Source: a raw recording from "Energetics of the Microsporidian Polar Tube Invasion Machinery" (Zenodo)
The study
The archive holds live imaging of spores of the microsporidian Anncaliia algerae in a germination (polar tube firing) assay. The polar tube is the spore's invasion apparatus. Spores were filmed in media with 0, 0.5, 1, 2, 3 or 4% methylcellulose, a thickener that raises viscosity; 0% is the control.

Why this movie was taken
It is spore 1 of the 0.5% condition, one of many single-spore clips collected to compare viscosities. It is a single greyscale panel of transmitted light (exact contrast method uncertain). There is no fluorescent marker: brightness reflects refraction and focus. There are 171 frames, 7.59 ms apart (about 132 per second), covering 0 to 1.29 s; even spacing is assumed. The field is 83.2 by 40.7 µm, at 0.1524 µm per pixel. Time 0 is only the clip start; the germination trigger, its timing and the temperature are unknown. The authors cropped in space and time around one spore, but no label marks which, and other spores and tubes may be in view. Light smoothing and a contrast curve that boosts faint detail were applied; out-of-focus parts may be hard to see.

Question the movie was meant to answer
How does polar tube firing proceed, in time and space, in a medium of this viscosity?

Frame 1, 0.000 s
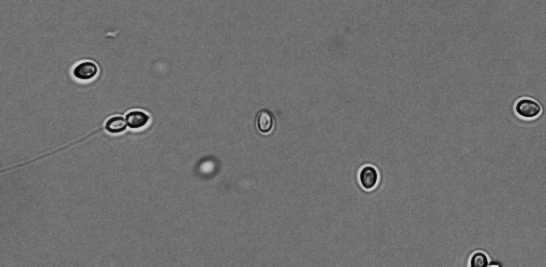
Each oval body here is an *Anncaliia algerae* spore about 3.5-4 µm long, a dormant parasite packed for a single shot. From other work, a rigid chitin and protein wall encloses the infectious sporoplasm, a posterior vacuole and a polar tube coiled beneath the membrane and anchored at the anterior end. Germination is thought to raise internal pressure, probably through water influx and vacuole swelling. The tube then bursts out at the anterior end, probably by turning inside out, and carries the sporoplasm, nuclei included, toward a host cell within about a second. The experiment asks how that ejection proceeds when 0.5% methylcellulose increases drag and resists flow.

Most in-focus spores look loaded: they are dark and strongly refractile, as expected of dense contents, and have no visible tube. One spore in the touching pair has already fired, since a thin tube runs from its free end for at least 17 µm and out of the field, and its paler interior suggests lost contents. The pale, thin-rimmed spore near mid-field may also be spent, although focus could contribute and no tube is visible. The spore beside the open area in the close-up is still intact, with no tube in the medium next to it.

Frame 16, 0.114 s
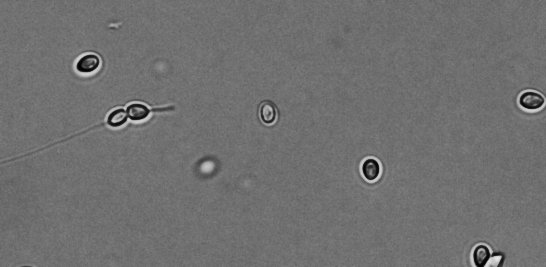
The dark spore of the touching pair, loaded until now, is firing its polar tube. Its free end was already tapered to a point at the start, probably the anterior apex yielding to internal pressure. A nub emerges there by about 0.04 s, and the end becomes rounder as the tube lengthens. The tube reaches roughly 1.2 µm by 0.061 s and 3.7 µm by 0.114 s. It therefore speeds up, from about 20 µm/s to about 60 µm/s, perhaps because breaching the wall and starting eversion is slower than feeding tube through an open exit.

The tube is straight and looks darker and thicker than its neighbour's spent one, consistent with an everting tube that still has uneverted tube packed inside it, though focus could contribute. The spore body stays dark and similar in length, so most contents are probably still inside. The in-focus spores shift together by about 1 µm, which is shared drift and not recoil from firing.

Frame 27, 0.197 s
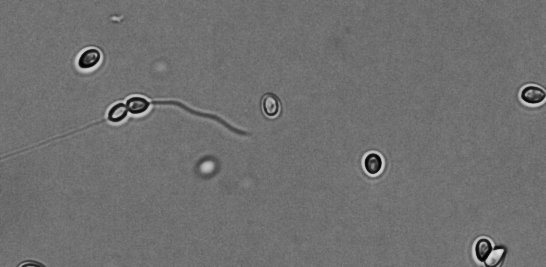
The germinating spore is now firing at its fastest rate so far. Its polar tube lengthens from about 3.7 to 16 µm in 83 ms, and the rate climbs from roughly 65 µm/s to about 200 µm/s.

New tube seems to be added at the tip. Bends at about 4 and 8 µm from the spore stay at those distances once formed, while growth continues beyond them. A rod pushed out from its base would be expected to carry its bends outward, so this supports eversion: the uneverted tube probably travels inside the stationary outer wall and turns over at the tip. Little of the everted wall then has to slide through the medium, so external drag need not rise much with length, which would help the tube speed up despite methylcellulose. The bends probably arise from uneven resistance or asymmetric eversion at the tip.

The spore body remains dark and similar in size, so there is no visible sign yet that the sporoplasm has left. The other dark spores show no tubes, so germination is not synchronous.

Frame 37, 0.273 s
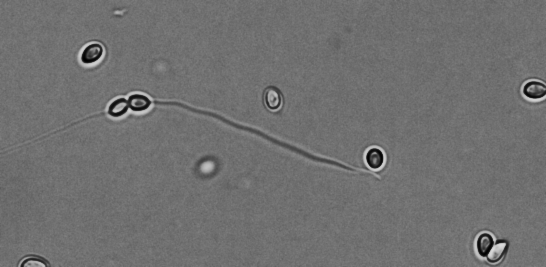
The spore is now everting its polar tube at a high, nearly steady rate. The tube grows from about 16 to 37 µm in 76 ms, or roughly 270 µm/s, and both halves of the interval give similar rates, so the earlier acceleration has levelled off. A steady speed while length more than doubles suggests that the driving pressure still matches the resistance. It also fits the idea that tip eversion keeps external drag from rising in proportion to length.

The first bend stays at the same distance from the spore, again supporting growth at the tip. The bends soften, however, so the everted wall is flexible and shifts slightly sideways rather than being strictly stationary.

The leading 4 µm or so turns thin and pale as the tip passes beside a loaded spore, probably because it leaves the focal plane, although a real change in tube contents is possible. That neighbour moves only with the shared drift, so there is no sign of a push or penetration. The firing spore remains dark, giving no visible sign of sporoplasm exit.

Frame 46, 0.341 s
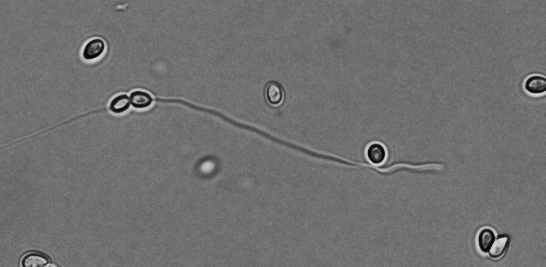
The spore is still everting its polar tube, but more slowly. The tube grows from about 37 to 47 µm in 68 ms, roughly 145 µm/s, or about half its earlier speed. Its advance falls from near 190 µm/s at first to about 120 µm/s later, so the steady phase is ending. Driving pressure may be running down while friction inside the lengthening tube builds up. Growth out of the focal plane could also make the slowing look greater than it is.

The tip turns sharply just past the loaded neighbour and then runs on in a gentle wave. That bend stays beside the neighbour while growth continues beyond it, again as expected for tip eversion. Contact may have deflected the tip, but the neighbour moves only with the shared drift. The dark-to-pale transition stays at the same place along the tube instead of travelling with the tip, which favours a focus change over a special tip content.

The firing spore's interior starts to pale from about 0.30 s, while its attached partner and the loaded spores keep their brightness. Dense contents are therefore probably beginning to leave while the tube is still growing, although most of the dark material remains and no sporoplasm is seen moving.

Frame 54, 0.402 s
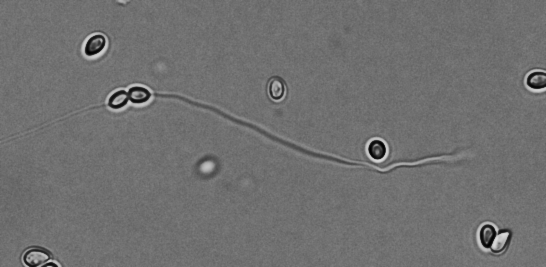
The spore is still everting its polar tube, but at a slower rate. Visible length grows from about 47 to 52 µm in 61 ms, roughly 80 µm/s, compared with 120 µm/s just before. Falling pressure or rising internal resistance would explain this, but the tip blurs as it leaves focus, so the true length and speed may be greater.

The tube beyond the loaded neighbour loses much of its wave and swings into a straighter course, while the bend beside that neighbour holds its place. New tube is therefore still added distally, and the everted wall remains flexible.

Near the end of the interval, the firing spore and its attached partner shift about 0.5 µm backward relative to other spores. Straightening tube or resistance ahead may be pushing them.

The firing spore's interior pales only a little further and dark material remains inside, while its partner and the loaded spores are unchanged. Contents are probably still leaving gradually, though sporoplasm exit is not visible.

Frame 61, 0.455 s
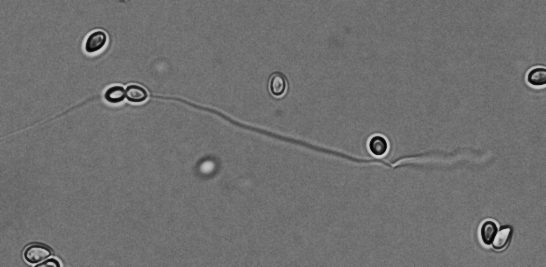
The firing spore now appears to be emptying as its polar tube nears full extension. Its interior pales progressively to a thin-rimmed body with a small remnant, much like a spent spore. Contents are probably entering the tube, although the pair's rotation could alter the contrast and no sporoplasm is seen leaving. The tube next to the spore also becomes thinner and fainter over about 4-5 µm, perhaps as dense contents pass on, or because the rotating spore tilts that stretch out of focus.

The visible tip advances about 3 µm by 0.44 s, then barely moves, although an out-of-focus end could still be growing. The bend sharpens and slides about 1.2 µm past the loaded neighbour, while the spore backs away by about 0.6 µm, so the spore and bend end about 1.6 µm farther apart. Straightening is too small to explain this lengthening between spore and bend, so earlier evidence for a fixed outer wall does not hold at this stage. The wall may be sliding or stretching, or the bend travelling along it. New distal waves and the spore's recoil and rotation suggest compression, probably from resistance ahead.

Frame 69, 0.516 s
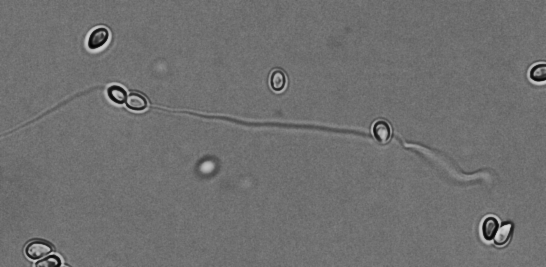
The polar tube has stopped visibly lengthening, and the firing spore and tube are now rearranging. Visible length stays near 55 µm, so fast pressure-driven eversion has probably ended or nearly so, unless growth continues out of focus. The bend past the neighbour now keeps a nearly constant distance along the tube from the spore, near 40 µm, although it moves another 1.3 µm past the neighbour as the spore and neighbour shift.

The whole bent tube is straightening about the neighbour. The firing spore pivots about its partner, shifting roughly 1.8 µm beyond drift, and the distal tube swings about 4 µm to the same side, its ripples merging into a broader curve. The middle of the tube and the neighbour move to the opposite side, the neighbour by about 1.6 µm beyond drift. This probably reflects elastic relaxation of a bent, flexible wall, slowed by viscous drag, with the neighbour carried along by contact or adhesion. The neighbour turns from round and dark to oval and paler after 0.49 s; tilting or lifting explains this better than germination, as it shows no tube of its own.

The firing spore remains pale. The faint stretch of tube beside it stays about 5 µm long rather than spreading outward, so it gives no sign of contents moving distally. No sporoplasm is visible at the tip.

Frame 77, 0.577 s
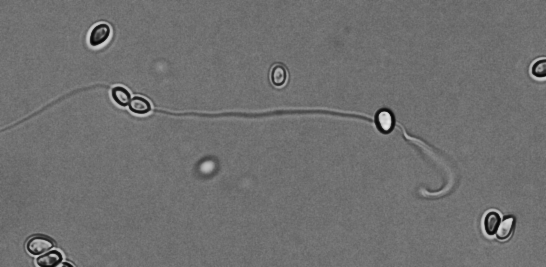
The spore's polar tube is no longer visibly lengthening (still about 55 µm), but its distal end flips from pointing onward to a backward hook. Most of the tip's sweep takes about 15 ms, faster than the tube ever grew, and the hook then settles more slowly. Midway, the end appears as a foreshortened, folded segment with a bright spot at the bend, so it probably swings through depth. A curved tube rolling about its long axis, perhaps releasing stored twist, would fit. Simple relaxation, my earlier explanation, does not account for this new hook, though late eversion against resistance might.

The bright spot sits at the bend and fades as the hook flattens, so a steeply tilted tube explains it better than emerging sporoplasm.

The neighbour gains a bright centre and thick dark rim, like the defocused spore elsewhere in the field, supporting lifting rather than germination. It moves nearly 1 µm beyond drift while the firing pair moves about 1.2 µm the opposite way, suggesting the tube mechanically links them. The firing spore stays pale, with no sporoplasm visible outside.

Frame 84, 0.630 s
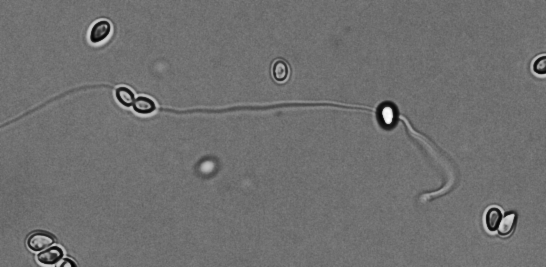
The firing spore's polar tube has nearly finished everting, and what remains is mainly slow rearrangement. Its end gains at most about 0.4 µm of visible length, and total length stays near 55 µm. The hook opens gradually, its tip moving about 1.5 µm relative to the drifting spores in 53 ms, far slower than the earlier flip. The hook persists, so the flip was not just a passing swing; the end has settled into a curved shape that drag and wall stiffness now change only slowly.

The tip looks slightly rounded and wider, with small bright spots. This could be the first sporoplasm reaching the opening, but a tip tilted through focus would look similar, and no separate droplet has formed.

The neighbour's rim thickens and its bright centre shrinks, while the nearby tube shows paler, paired edges. Both probably shift in depth together, which supports contact or adhesion. The firing pair moves about 0.6 µm beyond drift, partly toward the neighbour, so its recoil is no longer continuing. The firing spore stays pale with a small remnant, so most of its contents are probably already in the tube.

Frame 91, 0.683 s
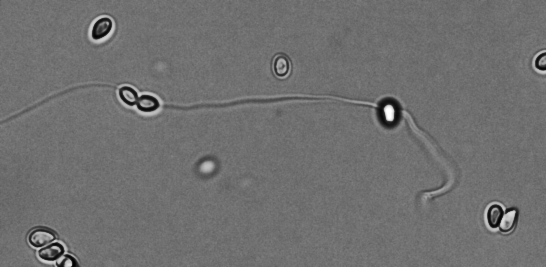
The polar tube looks mechanically almost settled, and its clearest change is at its tip. The firing pair moves only about 0.5 µm beyond the shared drift, toward the neighbour, and the lifted neighbour and hook largely follow that drift. The stored bending that drove the earlier flip and recoil has probably mostly relaxed.

At the tip, the compact, spotted end gradually becomes a faint, blurred extension about 1.5-2 µm long, turning away from the last in-focus stretch. Visible length rises by about 0.7 µm in 53 ms, roughly 13 µm/s. It could be the last of the tube everting out of focus, an existing end tilting into view, or sporoplasm starting to leave the opening. Its blur and lack of a rounded outline leave these unresolved, but the first would mean that eversion continues slowly.

The neighbour's bright centre shrinks slightly more and the adjoining tube brightens, consistent with both still shifting slowly in depth. The fired spore remains pale with its small remnant, so no further emptying is evident.

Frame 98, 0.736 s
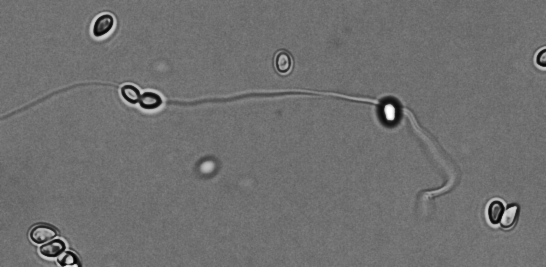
The polar tube continues to settle, and its tip still gains visible length slowly. The blurred extension beyond the hook lengthens by about 0.7 µm in 53 ms, or roughly 12 µm/s, more than twentyfold slower than peak firing. Its pale core now lies between two faint dark edges, as in a defocused tube, so it looks more like tube than emerging sporoplasm. It could be the last stretch everting under nearly spent pressure, or tube already everted tilting into view; no rounded droplet has formed.

The lifted neighbour and hook no longer follow the in-focus spores, which drift about 0.5 µm while these two move 0.2 µm or less, much like the defocused spore elsewhere. Slower flow at a different depth could explain this, supporting the idea that neighbour and distal tube lie out of plane together. The firing pair moves only about 0.2 µm beyond the in-focus drift, slightly toward the neighbour, so little recoil force probably remains. The fired spore still holds its small remnant, with no clear further emptying.

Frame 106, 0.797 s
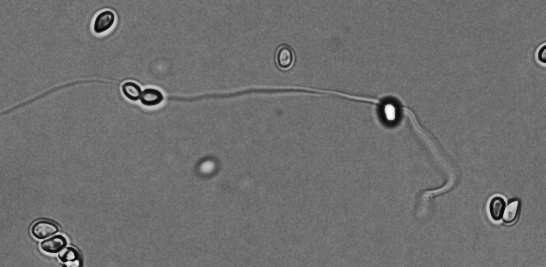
The polar tube is still lengthening at its tip, but more slowly. The blurred end beyond the hook gains about 0.4-0.5 µm in 61 ms, roughly 7 µm/s, or about half the rate of the last interval, while the hook itself holds still. Its two faint edges and pale core become slightly clearer, which still fits a defocused, possibly tilted tube. Growth confined to the far end fits a last trickle of eversion as driving pressure runs down or the packed tube is used up, though an end tilting slowly into view is not excluded. No droplet forms, and the fired spore's pale interior does not clearly change, so sporoplasm delivery remains unseen.

The in-focus spores drift about 0.6-0.8 µm, and the firing pair largely follows. The neighbour, the hook and the separate defocused spore barely move, strengthening the case that they share slower fluid at another depth, perhaps near a surface. The flexible tube spans both layers: its proximal part is carried with the spore and tilts slightly about the nearly stationary neighbour. This looks like passive flow rather than renewed recoil.

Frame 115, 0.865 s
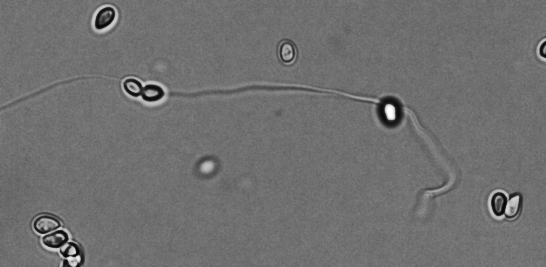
The polar tube is close to rest, but its tip still creeps: the blurred end beyond the hook gains about 0.3 µm in 68 ms, roughly 4 µm/s, and begins to lean sideways, while the hook moves less than 0.1 µm. Very slow eversion under residual pressure would fit, as new tube appears only at the end, but a flexible end tilting into view remains possible. The fired spore keeps its pale interior and small remnant, and no droplet forms at the tip. Sporoplasm could still be inside the tube or leaving out of focus, so delivery remains unresolved.

What else moves is passive. The in-focus spores drift another 0.5-0.8 µm, and the firing pair goes with them by about 0.6 µm. The lifted neighbour, the hook and the separate defocused spore shift by less than about 0.1 µm, as expected if they sit in nearly still fluid or are stuck to a surface. The proximal tube follows the spore, but its displacement fades to almost nothing at the neighbour, and its arch deepens slightly. The tube therefore probably behaves as a flexible tether, held at or near the neighbour and bent by flow rather than by the spore.

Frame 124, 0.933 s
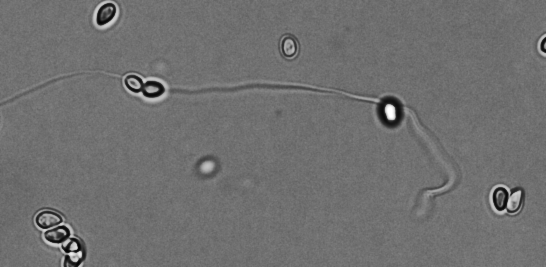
The polar tube is nearly still over these 68 ms: its blurred tip gains only about 0.1-0.2 µm, at the limit of detection, and leans slightly farther sideways while the hook keeps its place. Late elongation is now at its slowest, about 3 µm/s or less, but it has faded gradually, so this does not establish that eversion is over. The fired spore keeps its pale interior and small remnant, and no droplet appears at the tip. Sporoplasm may still be inside the tube.

Passive motion continues. In-focus spores drift about 0.6-0.9 µm, while the lifted neighbour, the hook and the separate defocused spore stay within about 0.1 µm. The firing pair moves roughly 0.6 µm, at the low end of that range, perhaps because the tube restrains it, though flow differing with depth could explain this too. The proximal tube swings with the spore, moving progressively less toward the neighbour without clearly arching further, so it mainly pivots about a point held there. Whether the neighbour is attached to the tube, stuck to a surface, or both remains unclear.

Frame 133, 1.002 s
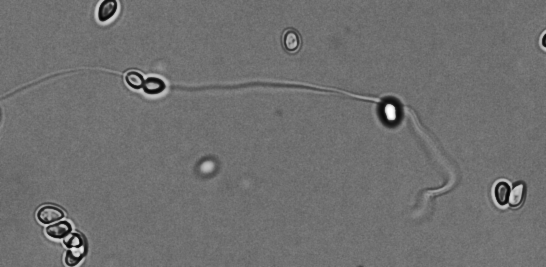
The polar tube's far end is changing again, slowly. The blurred tip gains about 0.3-0.5 µm over these 69 ms, and its last stretch turns sideways, its end shifting about 1 µm to begin a short foot. The hook moves less than 0.1 µm, so the change lies in the last few micrometres. A trickle of tube everting in a new direction would fit, because the older bends stay where they were; a flexible end swinging through depth is the alternative. The fired spore still has its pale interior and small remnant, and no droplet appears at the tip, so whether the sporoplasm lies in the tube, has left out of focus or was never delivered is still unknown.

Flow continues to carry in-focus spores about 0.6-0.9 µm, but the firing pair only about 0.5 µm. The pair moves mostly sideways to its tube, and its distance to the stationary neighbour hardly changes, so a taut tether is not needed to explain the lag. Bending stiffness, drag on tube lying in slower fluid, or uneven flow could each do so. By contrast, the partner's older spent tube drifts along with the pair and shows no comparable fixed point, suggesting that the new tube's holding point is local to the neighbour.

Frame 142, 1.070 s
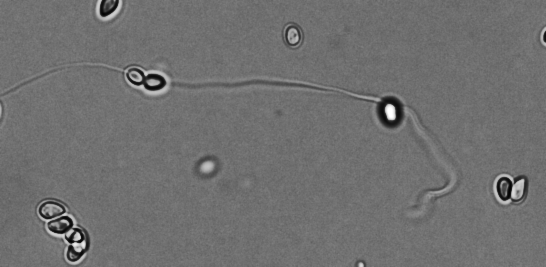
The far end of the fired spore's polar tube keeps extending slowly, and the sideways foot at its tip becomes clear. The tip reaches about 0.6 µm farther to the side and visible length rises by about 0.3-0.4 µm in 68 ms, roughly 5 µm/s, continuing the gradual turn rather than making a sudden one. The hook sags by only about 0.3 µm, so most of the change lies in the last few micrometres.

A little more tube is probably everting under weak residual pressure, with the new end following its own direction beyond fixed older bends. A flexible end swinging through depth could look similar. Sporoplasm pressing into the distal tube might also contribute, but no rounded droplet appears, and the spore's pale interior does not change visibly.

The neighbour remains stationary while flow carries the firing pair about 0.6 µm, much like other in-focus spores (0.5-0.8 µm).

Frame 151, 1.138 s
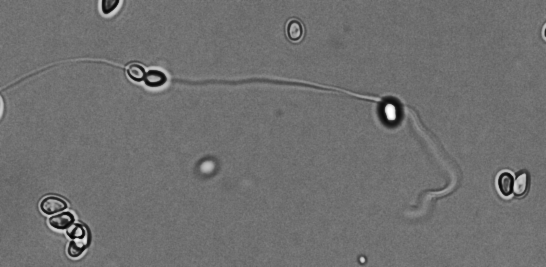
The polar tube is close to rest again, and the sideways foot at its tip has lasted through another 68 ms. The foot is therefore a real new shape, not a passing flicker. Its faint end reaches at most about 0.2-0.3 µm farther, near the limit of detection, and the hook's far limb sags by about 0.2 µm. The late lengthening thus continues at no more than a few micrometres per second, as expected if the little pressure left is almost balanced by resistance, though slow tilting of a flexible end is not excluded. No droplet forms.

The fired spore does not visibly change, but its rim now looks darker and thicker than its spent partner's. Describing it as thin-rimmed no longer fits; focus, tilt or retained material could explain this, so rim contrast is a weak measure of emptying.

Flow carries other in-focus spores about 0.8-0.9 µm and the firing pair about 0.6 µm. The neighbour stays still, and the proximal tube pivots passively toward it.

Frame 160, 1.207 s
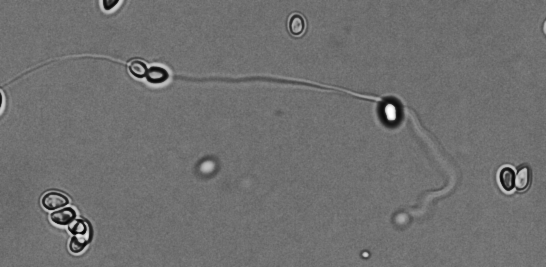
The polar tube has probably begun delivering its sporoplasm: a rounded body about 3 µm across, including its defocused rim, appears at the tip. Until about 1.184 s the sideways foot barely changes. Over the next 15 ms its end turns and reaches about 1 µm farther, and by 1.207 s the body is there, with a pale centre and faint dark rim. Sudden swelling exactly at the opening fits cargo squeezed through a narrow tube and rounding up once free. Defocus makes its size uncertain, and a tube end tilted on axis could mimic it, so persistence matters.

The tube around the hook loses about a third of its contrast as the body emerges, although the neighbour and the separate defocused spore keep theirs. That points to the tube thinning or losing contents rather than to a general focus change.

Emergence comes about 1.15 s after firing began and 0.7 s after most elongation ended. The spore shows no matching change, so the cargo was probably already in the tube, perhaps pushed out by residual pressure. The neighbour stays put and the hook shifts by only about 0.2 µm; other motion is drift.

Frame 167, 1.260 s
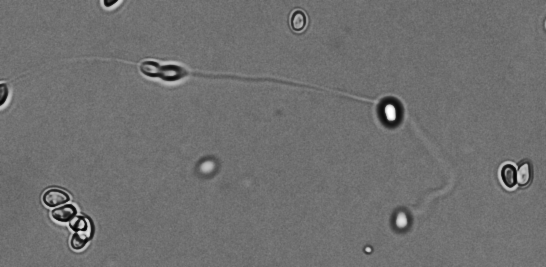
The polar tube has very probably delivered its sporoplasm: the rounded body at the tip persists and becomes a bolder oval, about 4-4.5 µm long including its defocused rim. A tilted tube end is now less likely. The body stays at the tip, so it has emerged but not visibly detached.

The firing pair now moves along the tube rather than with the flow, starting within about 8 ms of the body's appearance. It advances about 2 µm toward the neighbour while other in-focus spores shift little in that direction. The movement quickens, with about 0.8 µm in the last 8 ms, and the pair turns toward the line of the tube. The proximal segment shortens by about 2.2 µm without bowing further, while the neighbour and hook nearly hold still. This suggests a pull, probably from the tube shortening as its load leaves and pressure drops, although sliding past the neighbour or tilting could contribute.

The tube fades along its length. Around the hook it loses a further third or more of its contrast, while the equally stationary neighbour does not change, so thinning or loss of contents explains this better than focus. In the last frame the pair looks smeared along its path, as expected of fast motion during the exposure.

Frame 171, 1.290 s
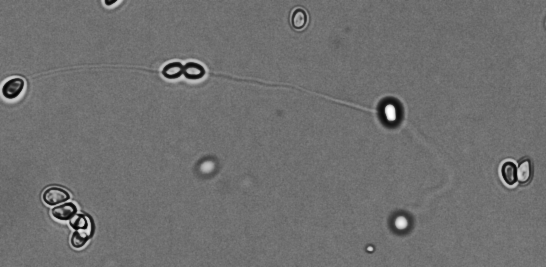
The polar tube appears to keep shortening after releasing its sporoplasm. The firing pair is drawn another 3.3 µm or so toward the stationary neighbour, in decreasing steps from about 190 to 45 µm/s, like stored tension relaxing against viscous drag. The proximal segment loses about 3 µm without bowing more, and the hook holds still, so sliding past the neighbour looks less likely. Tilting may still contribute. Earlier live imaging also reported tube shortening after cargo exit.

The pull probably passes through the pair into the older spent tube. A dark spore by that tube's far end advances about 2.5 µm in step with the pair, while other in-focus spores barely shift that way.

The released body rounds from oval to nearly circular within 8 ms, as expected of a soft, membrane-bound sporoplasm, and stays near the tip, without clear detachment. The fired spore now resembles its spent partner, supporting emptying, and its tube looks thinner, though changing depth contributes to both. Firing to release took about 1.2 s.

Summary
A microsporidian spore stores its polar tube coiled inside a rigid wall, and internal pressure is thought to turn the tube inside out into a hollow needle for the sporoplasm. Here one spore of a touching pair began firing by about 0.04 s. Extension sped up from about 20 to 270 µm/s (0.20-0.27 s), then slowed as pressure probably fell or internal friction grew. Visible length reached about 55 µm by 0.45-0.5 s. The spore paled gradually from about 0.30 to 0.49 s, while the tube was still growing, probably as its contents entered the tube.

The flexible tube then rearranged: it straightened about a neighbouring spore that became its holding point, and its end flipped into a hook at 0.52-0.56 s. The tip never fully rested. It gained about 4 µm more between 0.58 and 1.18 s, at about 13 µm/s falling to a few µm/s, and its end turned into a sideways foot between about 0.9 and 1.07 s. At 1.207 s a rounded body, very probably the sporoplasm, appeared at the tip. From then the tube lost contrast and shortened, drawing the spore pair forward.

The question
The movie answers partly. It shows one complete firing in 0.5% methylcellulose: emergence (0.04-0.11 s), acceleration (0.11-0.20 s), fast steady extension (0.20-0.27 s), slowing (0.27-0.45 s), a slow creep of the tip (to about 1.18 s), and probable cargo release (1.199-1.207 s). Bends keeping their distance from the spore at 0.114-0.197 s support growth at the tip by eversion. The elongation, delay, release and shortening match the sequence reported before (PMC10931468), and the peak speed is close to the 300 µm/s reported for this species (PMC10468886).

Final length and late speeds are uncertain because the distal tube left focus, and slow tilting could pass for late growth. Sporoplasm movement inside the tube was not seen, and its identity rests on shape, timing, position and the same event in two other 0.5% spores. One spore cannot show what viscosity changes, and contact with the neighbour may have altered the later course.

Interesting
1. Release came about 0.7 s after most elongation ended, although the spore had already paled, and the tip crept forward throughout the delay. Cargo may wait until the last tube everts, squeeze slowly through the tube, or be held up at the hook. A terminal J-shaped hook is known in this species (PMC10468886), so the hook need not come from the neighbour. I am fairly sure of the delay and unsure of its cause. Labelling nuclei or sporoplasm membrane and comparing straight with bent tubes would test this.

2. At release the tube lost contrast even where it stayed still, next to a neighbour whose contrast did not change, and the spore-to-neighbour segment lost about 5 µm as the pair moved toward the neighbour. Cargo-filled tube may be distended and stretched, then recoil as pressure falls. I am fairly confident of thinning or emptying and moderately confident of shortening, because tilt may contribute. Three-dimensional imaging of tubes with attached beads would separate shortening from tilt.

3. Early bends kept their place, but near 0.45 s a bend slid about 1.2 µm past the neighbour while the spore recoiled. Late resistance may make the outer wall slide or stretch, adding external drag. My confidence is low to moderate, since the bend itself could travel along the tube. Spot-labelling the everted wall and tracking marks across viscosities would decide.

